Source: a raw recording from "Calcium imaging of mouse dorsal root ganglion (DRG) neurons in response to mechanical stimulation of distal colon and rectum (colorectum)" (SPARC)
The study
The authors record mouse dorsal root ganglion (DRG) neurons ex vivo, with the ganglia still connected to the distal colon and rectum, to characterise how colorectal afferents respond to mechanical and chemical stimuli and to map where their cell bodies lie in thoracolumbar and lumbosacral ganglia.

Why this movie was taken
It is one of many recordings, across mice, ganglia and stimuli, not chosen for what it shows. It is an L6 ganglion from mouse 20200923 (saline group). The file name indicates graded colorectal distension (15 to 60 mmHg); "Lyr3" may mean a third focal layer, but this is not explained. VGLUT2 sensory neurons express GCaMP6f (brighter when calcium rises); widefield. Only a small share of a ganglion's neurons serve the colon. Left: fluorescence as deposited, reduced in size. Right: the same field aligned, showing each spot's rise over baseline relative to its surroundings (black none, white 8%), lightly smoothed in space and time. It hides field-wide changes; movement, focus shifts, debris or dust can light it up. There are 175 frames, one in 7 of 1225, so brief events can be missed. Frame times, stimulus onset and scale are not recorded; complete recordings of this series last about 30 to 35 s.

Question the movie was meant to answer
Does calcium change in any neurons of this ganglion during the distension recording, and if so, where and when?

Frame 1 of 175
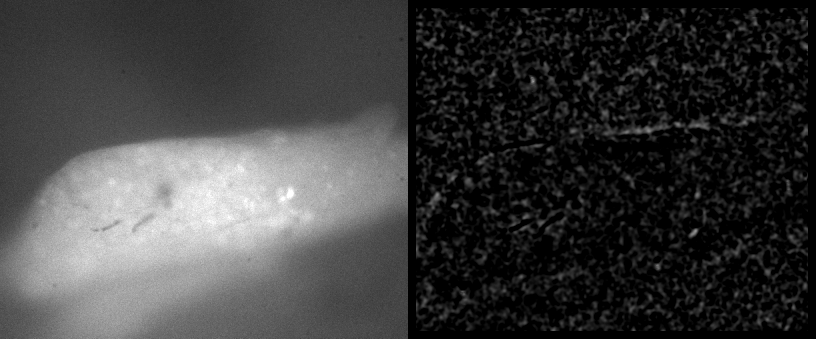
The L6 ganglion holds the cell bodies of sensory neurons, each sending one axon branch to peripheral tissue and another into the spinal cord. A minority innervate the distal colon and rectum, mostly through the pelvic nerve in mice. When distension stretches the gut wall, mechanically gated channels in their endings depolarise the terminal and spikes travel toward the cord. Spikes that invade the soma open voltage-gated calcium channels, so GCaMP6f in that cell body should brighten quickly and fade over a second or more as calcium is cleared. The experiment asks which few somata do this as pressure rises; low- and high-threshold afferents would probably join at different pressures.

At this moment the ganglion looks close to rest. VGLUT2 neurons appear as faint round somata within a diffuse glow from out-of-focus cells and fibres, and the rise map shows mostly noise. A small cluster toward the tapering end is much brighter, yet has no clear matching rise, so its brightness probably reflects strong GCaMP expression or high resting calcium. One small spot near that cluster is too isolated to call a response yet. The streaks along the ganglion margin and the dark rods fit slight tissue movement rather than calcium entry.

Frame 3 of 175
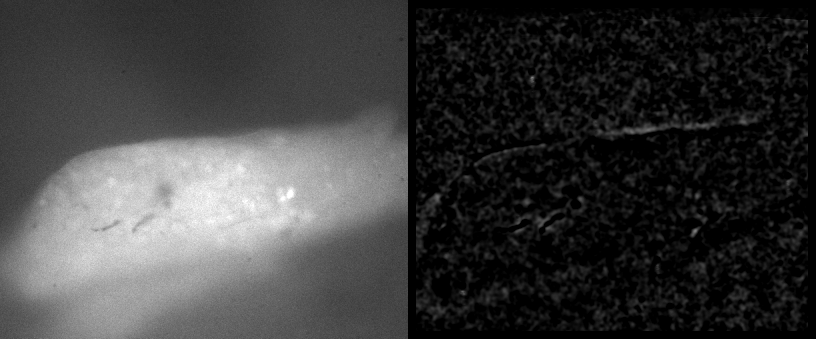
No VGLUT2 soma shows a convincing calcium rise over this interval, probably about half a second, so the ganglion still looks at rest. Either the distension has not begun, or its pressure has not yet recruited a colorectal afferent whose soma lies in this focal layer; the frames cannot separate these. The strongly fluorescent neurons toward the tapering end hold their brightness without a matching rise, which again fits high expression or high resting calcium better than new firing.

The tissue itself is shifting slightly: the ganglion margin stays lit as a thin line, and the dark rods now carry paired bright and dark edges, as displaced objects do. The small spot beside the bright cluster persists, but it has drawn out into a short streak with a dark flank, so movement of a fibre or tissue edge now explains it better than a round soma filling with calcium.

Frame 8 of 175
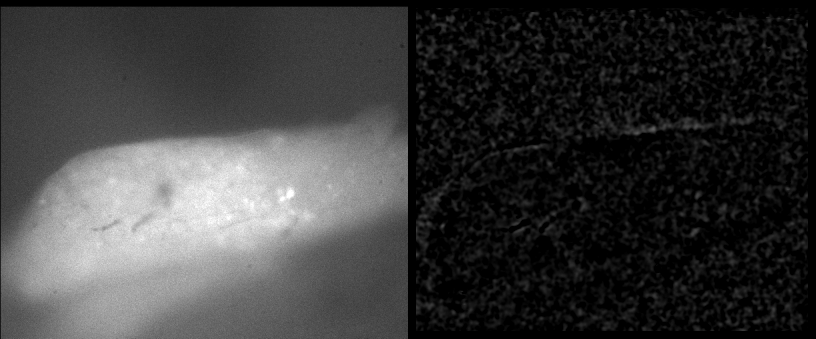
The L6 neurons remain quiet: over roughly one second, no VGLUT2 soma shows a rounded, sustained calcium rise above the noise. The bright neurons toward the tapering end keep their steady fluorescence, still without a matching rise, so they show no sign of a new burst of firing.

What changes is the tissue's position, probably because the gut is starting to distend and pulls on the tethered ganglion. In the last two frames an empty strip opens along the top of the deposited image, so the preparation has begun a fast shift that was compensated. Two other recordings of this ganglion, at other focal layers, shift at the same moment, whereas a mucosal-flow recording from another mouse shows no such step. A repeatable onset fits a timed stimulus better than bath flow or settling, although no pressure trace confirms it.

The lit margin, the edges of the dark rods and the short streak beside the bright cluster all weaken together meanwhile. A speck outside the ganglion, where no soma lies, fades too. Calcium clearance in one neuron would not dim all of these at once, so this strengthens the movement explanation for the streak.

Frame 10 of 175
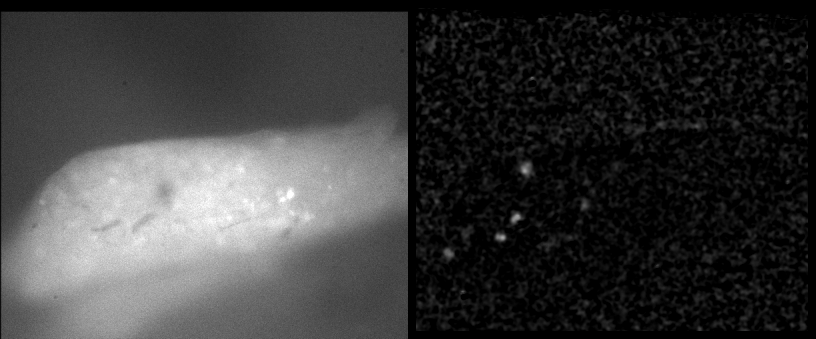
Several VGLUT2 neurons now appear to fire together, the first convincing calcium rises in this recording. Four compact, soma-like spots emerge in the broader half of the ganglion, well away from the bright cluster: one in its upper part, two beside the dark rods and one further toward the blunt end. Three are faintly up midway, and all four are clear by the end, within probably less than half a second. A fifth, near the dark patch, is weaker and less certain.

The rises start as the fast tissue shift finishes. The ganglion has nearly reached its new position when the somata are first faintly up, yet they keep brightening after it stops. Movement explains that poorly: the spots are rounded and growing while the margin and rod edges fade, though the pair beside the rods deserves more caution. The rises are only a few percent, so they barely show in the raw fluorescence.

Near-simultaneous onset in separated cells, within a few tenths of a second of the shift, fits the first distension step exciting low-threshold colorectal afferents. In this kind of preparation the first step is 15 mmHg, and afferents with thresholds below 20 mmHg are classed as low-threshold [PMC6513768]. A tug on the nerve by the same shift could also contribute. The bright cluster stays unresponsive.

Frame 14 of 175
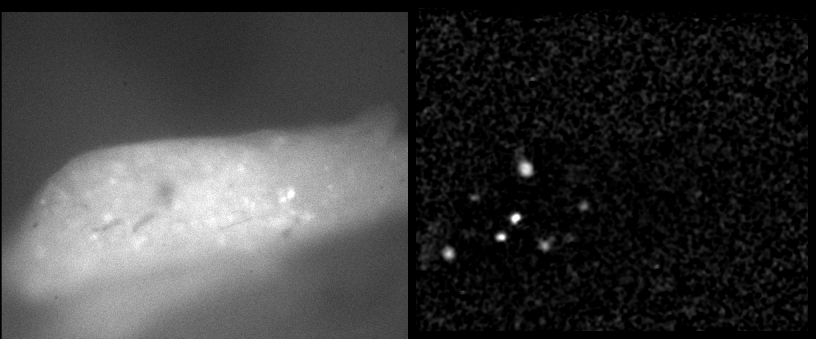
The responding L6 neurons are still loading calcium, and recruitment is widening. The upper soma, the pair beside the dark rods and the soma toward the blunt end all climb throughout this interval, probably under a second, the last more slowly by the end. GCaMP6f peaks quickly after a single spike, so a climb this long suggests repeated firing with summating calcium, although the map's temporal smoothing stretches it somewhat.

A further soma below the rods joins slightly later and strengthens. A fainter soma on the blunt side of the pair, level with the dark patch, also begins to rise. The weak cell just below the dark patch peaks and then eases a little, so it now looks like a modest real response. These staggered starts and unequal sizes may reflect different thresholds, firing rates or depth of focus.

The rod pair also brightens in the raw fluorescence, to roughly a tenth above its later level, and stays compact without dark flanks, which eases the earlier caution about movement. The ganglion holds its new position almost unmoved while calcium climbs, so the cells are responding to a maintained stretch rather than to a brief tug.

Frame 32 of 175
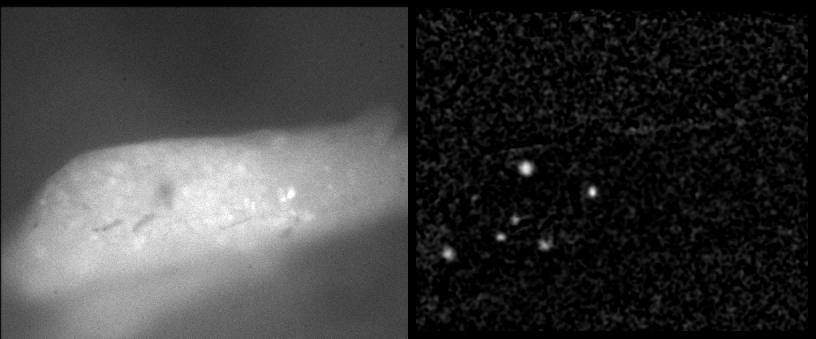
The active L6 neurons now diverge under a maintained stretch: some keep their calcium up while others recover and one new cell joins, over probably three to four seconds. The upper soma peaks early and then eases, still strongly raised, while the somata at the blunt end and below the rods hold fairly steady. Such plateaus probably need continued firing, since calcium from a single burst should largely clear in this time. The rod pair declines late, especially its upper member, which also dims in the raw fluorescence. That decline begins more than a second before the tissue moves, so its firing is probably adapting.

The weak cell just below the dark patch fades early. A separate compact spot beside the patch appears as it goes, about two seconds into the stretch, then climbs to the end. Because the displacement does not change over that time, long latency or a slow build-up of firing explains this cell better than a higher threshold. The blunt-side soma strengthens to a modest plateau and eases toward the end, so it is a genuine, weak responder. A faint neighbour of the soma below the rods also rises.

In the last frame the margin reappears as the ganglion springs part of the way back, so the first distension step has probably just ended, nearly five seconds after it began. Sustained and adapting responses side by side fit that step.

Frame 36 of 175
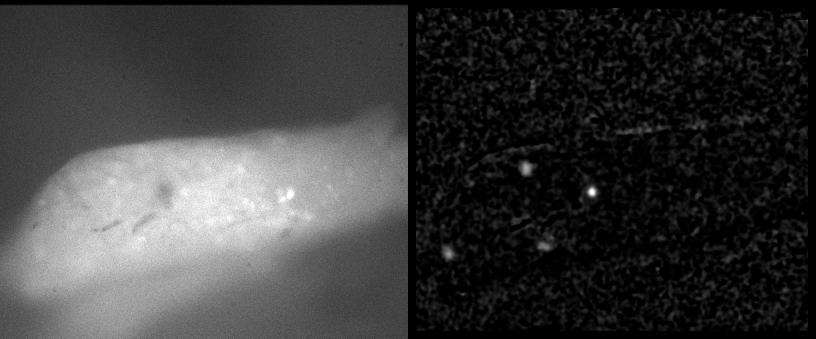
The gut is probably relaxing after the first distension step, and the neurons that followed the stretch most closely fall silent. The ganglion slides back toward its resting position, which accounts for the margin and rod-edge streaks that strengthen here. The lower member of the rod pair fades smoothly into noise over probably less than a second, about the pace expected if firing stops and the soma clears its calcium. The upper member, already declining, fades too, leaving thin streaks along the rod edge, and the blunt-side soma disappears with them.

The upper soma keeps easing, and the somata at the blunt end and below the rods weaken slightly but remain up. The cell beside the dark patch does not decline at all and even rises slightly, so a uniform loss of focus explains this poorly. Persisting calcium after release suggests either after-discharge in some afferents or slow calcium clearance in their somata. Residual stretch is also possible, because the ganglion has not gone fully back. No new soma joins.

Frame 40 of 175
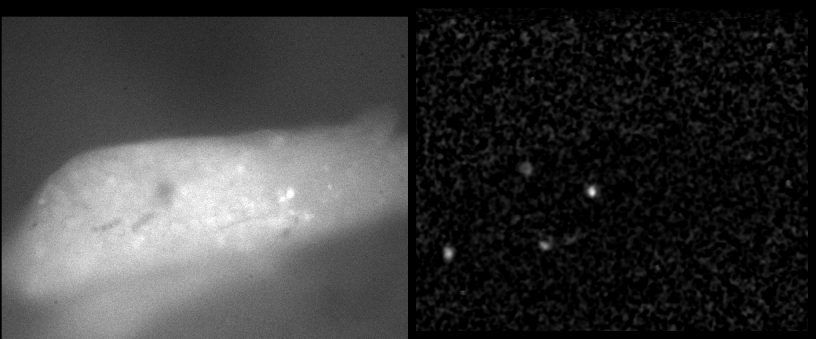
The L6 neurons sit between two stretches. The upper soma loses much of its remaining calcium, fading step by step to a dim spot over probably less than a second, while the cell beside the dark patch stays strongly raised. The upper soma's decline began several seconds ago under steady stretch and quickened once the ganglion moved back, which fits adaptation followed by loss of drive, with clearance now outpacing entry. The soma below the rods holds at a low level.

In the last frame the ganglion jumps again, further than the first time, and the margin and rod-edge streaks vanish as the rods blur. The same jump occurs at this moment in two other recordings of this ganglion, so it is probably the start of the second distension step. The blunt-end soma looks slightly more intense and compact with that jump, which could be renewed firing or a small focus change. The pair beside the rods has not yet returned, so its loss is better explained by calcium recovery than by displacement. Because the gut was probably slack for most of this interval, the cells that stayed up were not being held by the full stretch. No new neuron joins.

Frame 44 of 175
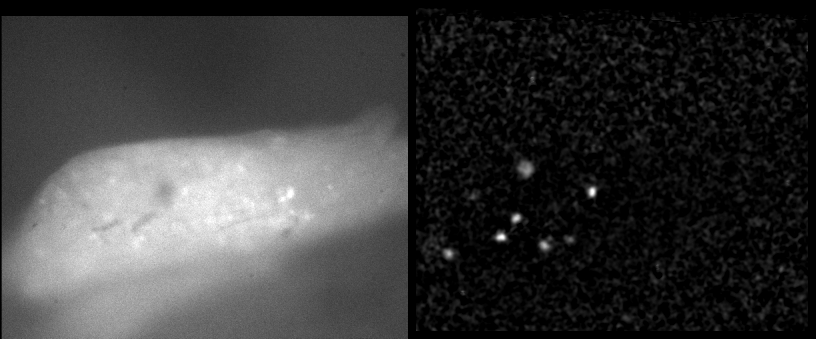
The second stretch now drives the afferents again: the two neurons flanking the dark rod load calcium once more, so their earlier silence was a pause between steps rather than the end of their response. Both emerge from noise together, a few tenths of a second after the ganglion jumped, and climb over probably less than a second, the lower one more strongly. The upper soma reverses its decline and partly recovers, the soma below the rods strengthens slightly, and its weak neighbour becomes compact. The blunt-side soma is again just visible.

Joint reactivation of separated neurons this soon after the jump is what a second pressure step should produce in stretch-sensitive afferents, and it makes a spontaneous contraction less likely. In isolated mouse colon, migrating motor complexes come every one to three minutes [PMC4021129]. The blunt-end soma rises briefly and then eases, while the cell beside the dark patch stays high, so the afferents are not all following the same time course.

Faint streaks edge the rods, so a focus change may alter the pair's apparent size. The ganglion holds still while the spots grow, and the upper soma recovers far from the rods, both of which favour firing.

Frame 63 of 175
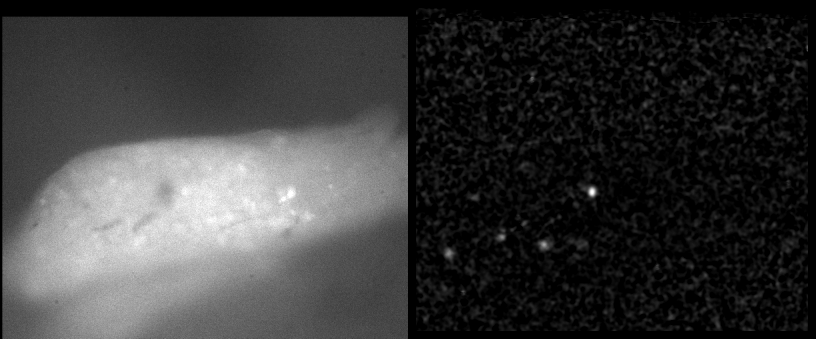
Firing adapts under the second maintained stretch. The ganglion keeps its displaced position throughout, yet both rod neurons lose calcium over probably three to four seconds, out of step. The upper member fades first, leaving only small streaks at the rod edge, while the lower one peaks early, then sinks stepwise to a faint spot. The upper soma also loses calcium gradually and is almost at baseline by the end. With the stretch apparently constant, afferent adaptation explains these losses better than a transient drive such as a passing contraction.

The blunt-side soma strengthens modestly and then eases within the same period, as it did in the first bout, so it is a weak responder to the same drive.

The neuron beside the dark patch stays strongly raised, and the somata at the blunt end and below the rods remain modestly up. Their persistence points to slowly adapting firing, although slow calcium clearance could contribute. Residual rod-edge streaks still indicate a slight displacement, but separate time courses at a fixed position argue against it explaining everything.

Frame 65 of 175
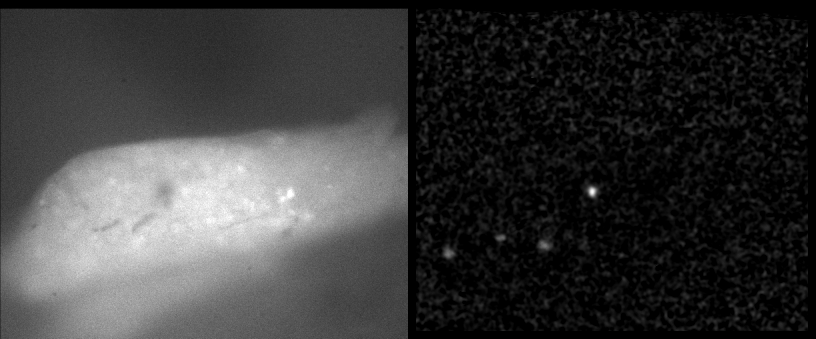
The second distension step is probably ending, and it leaves a small set of L6 neurons with raised calcium. In the last frame the ganglion springs back toward its resting position, as it did after the first step, and the rod-edge streaks vanish. The neuron beside the dark patch stays strongly raised over what is probably under half a second, so it is likely still firing or clearing calcium slowly. The somata at the blunt end and below the rods dim slightly, and the last faint spot beside the rods also weakens a little. The weak neighbour of the soma below the rods and the blunt-side soma sink toward noise, and the upper soma is barely distinguishable. No new neuron joins.

The larger cells stay compact through the shift, which supports real calcium in those somata. Most of the weakening before the release was adaptation; the frames here are too few to show how much the release itself adds.

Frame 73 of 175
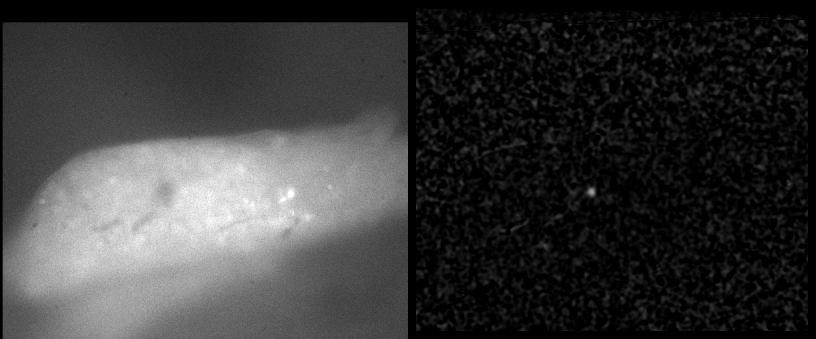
With the stretch released, the L6 neurons that still held raised calcium lose it one after another over probably one to two seconds. The ganglion stays near its resting position for most of this time. The last spot beside the rods disappears first. The somata at the blunt end and below the rods then fade, the former into noise and the latter to a barely visible trace. The neuron beside the dark patch stays strongly raised for about a second after the release and then dims markedly, its first clear decline.

Losses in separated cells right after the ganglion moved back fit a drop in gut pressure, with each soma clearing calcium at its own rate. The patch cell's late decline does not fit a high-threshold afferent, which should stop early; after-discharge or slow clearance would explain it better.

In the last frame the ganglion jumps again, further than before, and the rods blur. Two other recordings of this ganglion jump at the same moment, so this is probably the onset of a third distension step. The patch cell had already lost about a third of its signal before that jump, so defocus explains little of its dimming.

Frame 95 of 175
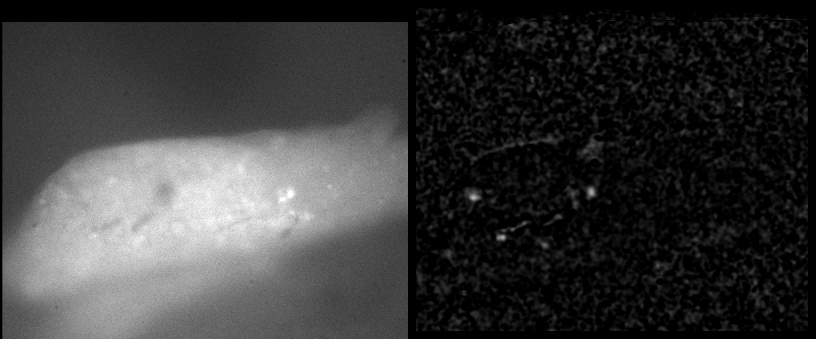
The third stretch recruits the afferents again, so the preceding collapse was the gap between steps rather than the end of the response. Within probably less than a second of the ganglion's jump, calcium rises in the rod pair, mainly its lower member, and in the blunt-side soma, the cell that responded weakly in the first two bouts. That soma now becomes one of the strongest, as an afferent that encodes stretch intensity might do. The upper soma, strong in the first bout, does not respond, and the upper rod neuron manages only a brief, weak rise.

The neurons then diverge over probably four seconds while the ganglion holds its position. The blunt-side soma stays raised. The blunt-end soma rejoins weakly and later eases. The neuron beside the dark patch sinks into noise, then returns strongly while the lower rod cell fades; that cell and the soma below the rods reappear at the end. Opposite time courses at a fixed position fit separate intermittent firing better than one shared calcium signal or a focus change.

The margin and rod edges are lit throughout, and the rods have lost contrast, so some defocus accompanies the larger displacement. It cannot easily explain why the upper soma is silent while neighbours respond; adaptation to closely repeated stretches is more likely. The diffuse patch near the upper margin, beside a dark speck, is probably movement.

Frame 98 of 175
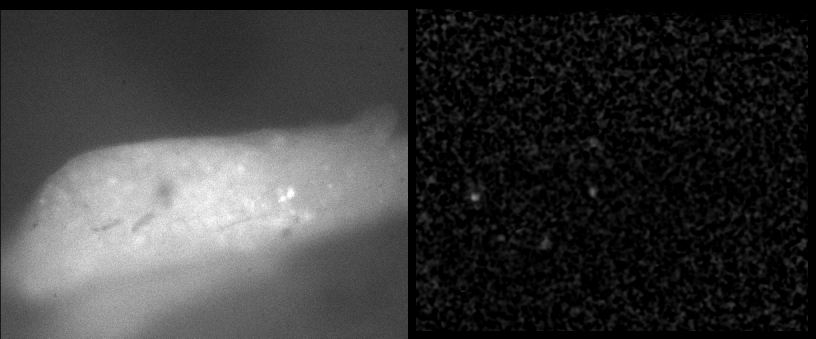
The third distension step is probably ending, and the active L6 neurons let calcium fall at different rates over probably half a second. The ganglion starts back toward its resting position in the last two frames, as it did after the earlier steps. The lower cell beside the rods fades most, step by step to a faint trace, so it has probably stopped or slowed its firing. The blunt-side soma and the neuron beside the dark patch dim but stay clearly raised. The soma below the rods strengthens slightly, then becomes weaker and more diffuse. The blunt-end soma is no longer distinguishable, and no new neuron joins.

The margin and rod-edge streaks disappear as the preparation moves back, and the diffuse patch near the upper margin starts to weaken with them, supporting its reading as movement. The rods sharpen while the cell beside them fades, whereas in the second bout that cell brightened while the rods were blurred. Rod focus alone therefore does not give it its signal, and a fall in firing with the falling stretch is the simplest account.

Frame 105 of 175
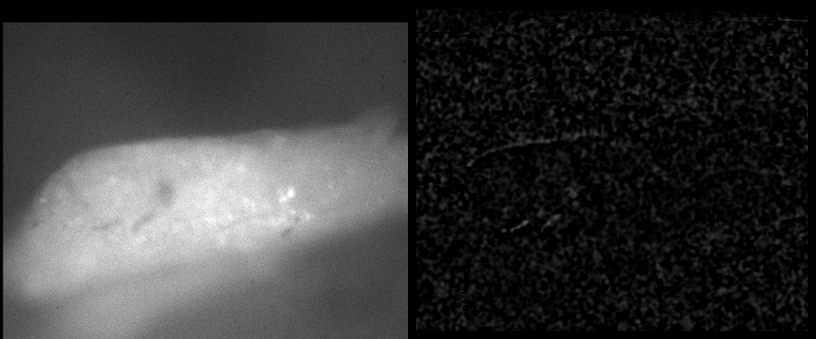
The gut is probably slack again, and every L6 neuron that was still raised loses its calcium signal within probably about a second, so the visible layer returns to near baseline. The soma below the rods goes first, along with the last trace of the lower rod cell, over roughly half a second. The blunt-side soma and the neuron beside the dark patch then dim step by step until neither is distinguishable. That graded fall after the ganglion moved back is about the pace expected if spiking stops and the somata pump calcium out. The patch neuron clears promptly this time, so its long plateau after the second step was probably continued firing rather than slow clearance alone.

The rods stay sharp while these cells fade, so real recovery is favoured over defocus. In the last frame the ganglion jumps once more, and the rods blur. The margin and rod edges lit by that jump are movement, as probably is a faint smudge over the patch. The jump comes at the spacing of the previous ones and at the same moment as in two other recordings of this ganglion, so it is probably the start of a fourth distension step.

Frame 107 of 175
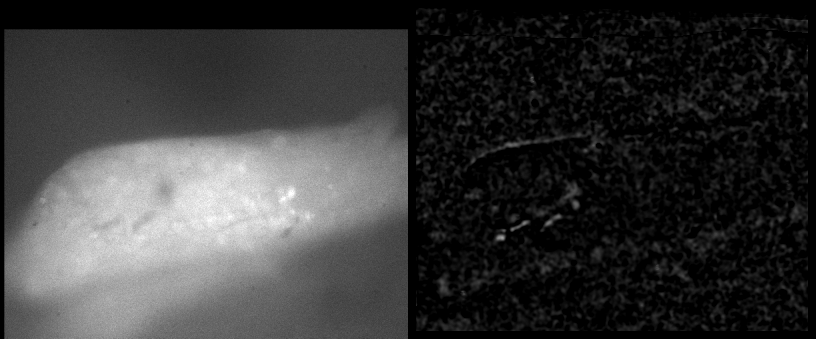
The fourth stretch is arriving, and one L6 neuron is already responding, although most of the new signal comes from the ganglion moving. The preparation shifts further than in any earlier step. The margin, both rod edges and the smudge over the dark patch strengthen together with it over probably less than half a second, and diffuse haze appears toward the lower blunt end. Calcium entry in single somata would not light all of these at once.

The exception is the lower rod cell. It is barely present midway and brightens sharply at the end, after the streaks have made most of their rise, at the place it occupied in every earlier bout. That delay, its rounded shape and its position fit early calcium entry, although its closeness to a moving edge warrants some caution. A small round spot just below the patch rises with the movement and lies beside, not on, the weak early responder, so it is probably displacement too.

The blunt-side soma is only starting to show and the soma below the rods stays silent, so recruitment is at its very start.

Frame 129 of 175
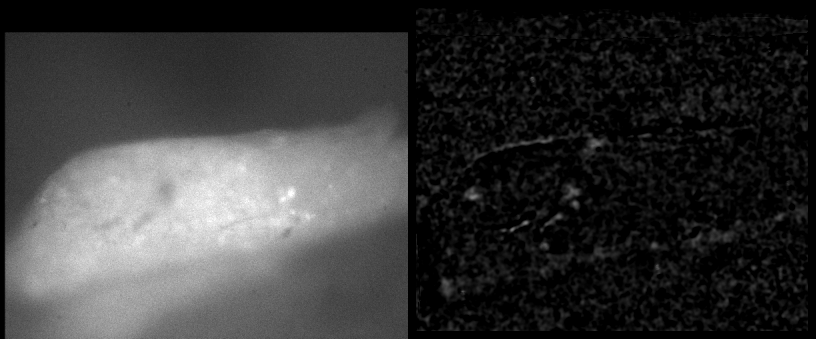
The fourth and largest stretch recruits L6 neurons in sequence. The lower rod cell is already raised, the blunt-side soma loads calcium over probably about a second, and the soma below the rods, nearly silent in the third bout, follows. All three are raised together for a second or more, which suggests repeated firing. The lower rod cell then drops out abruptly, the soma below the rods declines later, and the blunt-side soma stays clearly raised, easing only at the end. The blunt-end soma shows no more than a weak rise. The neuron beside the dark patch gives one brief, small rise and does not rejoin, and the upper soma stays silent.

The ganglion holds its displaced position and the margin, rod edges and smudge over the patch stay lit almost unchanged while these cells switch on and off one by one. Displacement alone therefore does not set their signals.

The four bouts have each begun within about a second of a jump of the ganglion, each jump larger than the last and held for four to five seconds. That matches four five-second steps from 15 to 60 mmHg, as used in earlier work with this kind of preparation [PMC6513768], and makes spontaneous contractions an unlikely cause. Fewer cells respond at the largest stretch than at the smallest, which probably reflects adaptation or desensitisation over closely repeated steps, with some defocus. Because stretch and displacement coincide, tugging on the nerve is not fully excluded.

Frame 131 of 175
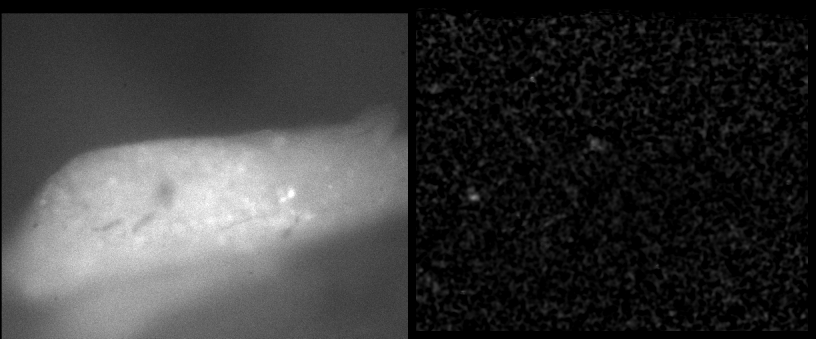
The fourth distension step is probably being released, with one L6 neuron still clearly active. The preparation springs back a long way and the rods sharpen. The margin and rod-edge streaks, the smudge over the dark patch and the haze low at the blunt end fade together with it, which supports reading them as movement. The blunt-side soma outlasts them over what is probably under half a second, becoming more compact and then dimming slightly, so its signal is most likely real calcium, either from continued firing or not yet cleared.

The soma below the rods goes on declining gradually into the noise, as it had begun to do before the release, so its fall fits calcium clearance after firing thins out.

A diffuse spot just inside the upper margin also survives the shift, weakening slightly. It lies well away from the upper soma and brightened with each of the larger displacements, so it is more likely tissue displaced near the margin than a neuron, although an out-of-focus cell is not excluded. No new neuron joins.

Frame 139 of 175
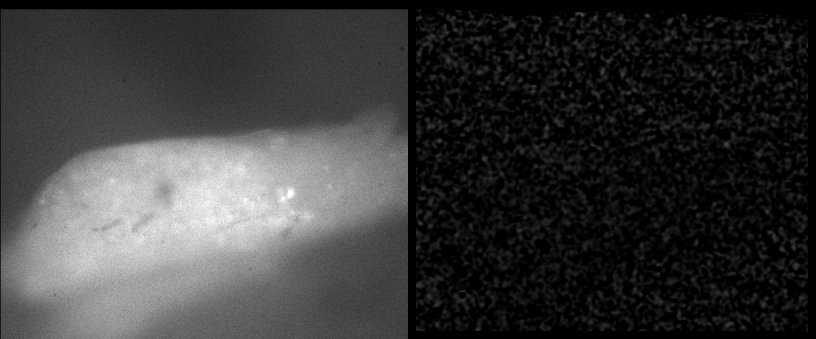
The fourth bout ends after the release, and the visible layer of L6 neurons returns close to baseline over probably one to two seconds. The blunt-side soma dims and spreads slightly, then is lost in the noise within probably about a second. This is about the pace expected for calcium clearance once the stretch is removed and firing stops. The ganglion is by then only creeping back toward its resting position, so a focus change adds little.

The diffuse spot inside the upper margin goes almost together with it, leaving a small remnant with a dark flank, which suggests displacement rather than a neuron.

A faint spot then appears at the edge of the rod farther from the blunt end and fades over probably less than a second. It lies well away from the lower rod cell and beside a moving edge, so it is better read as residual movement than as renewed firing. Every soma that responded is now quiet, as it was after the third step.

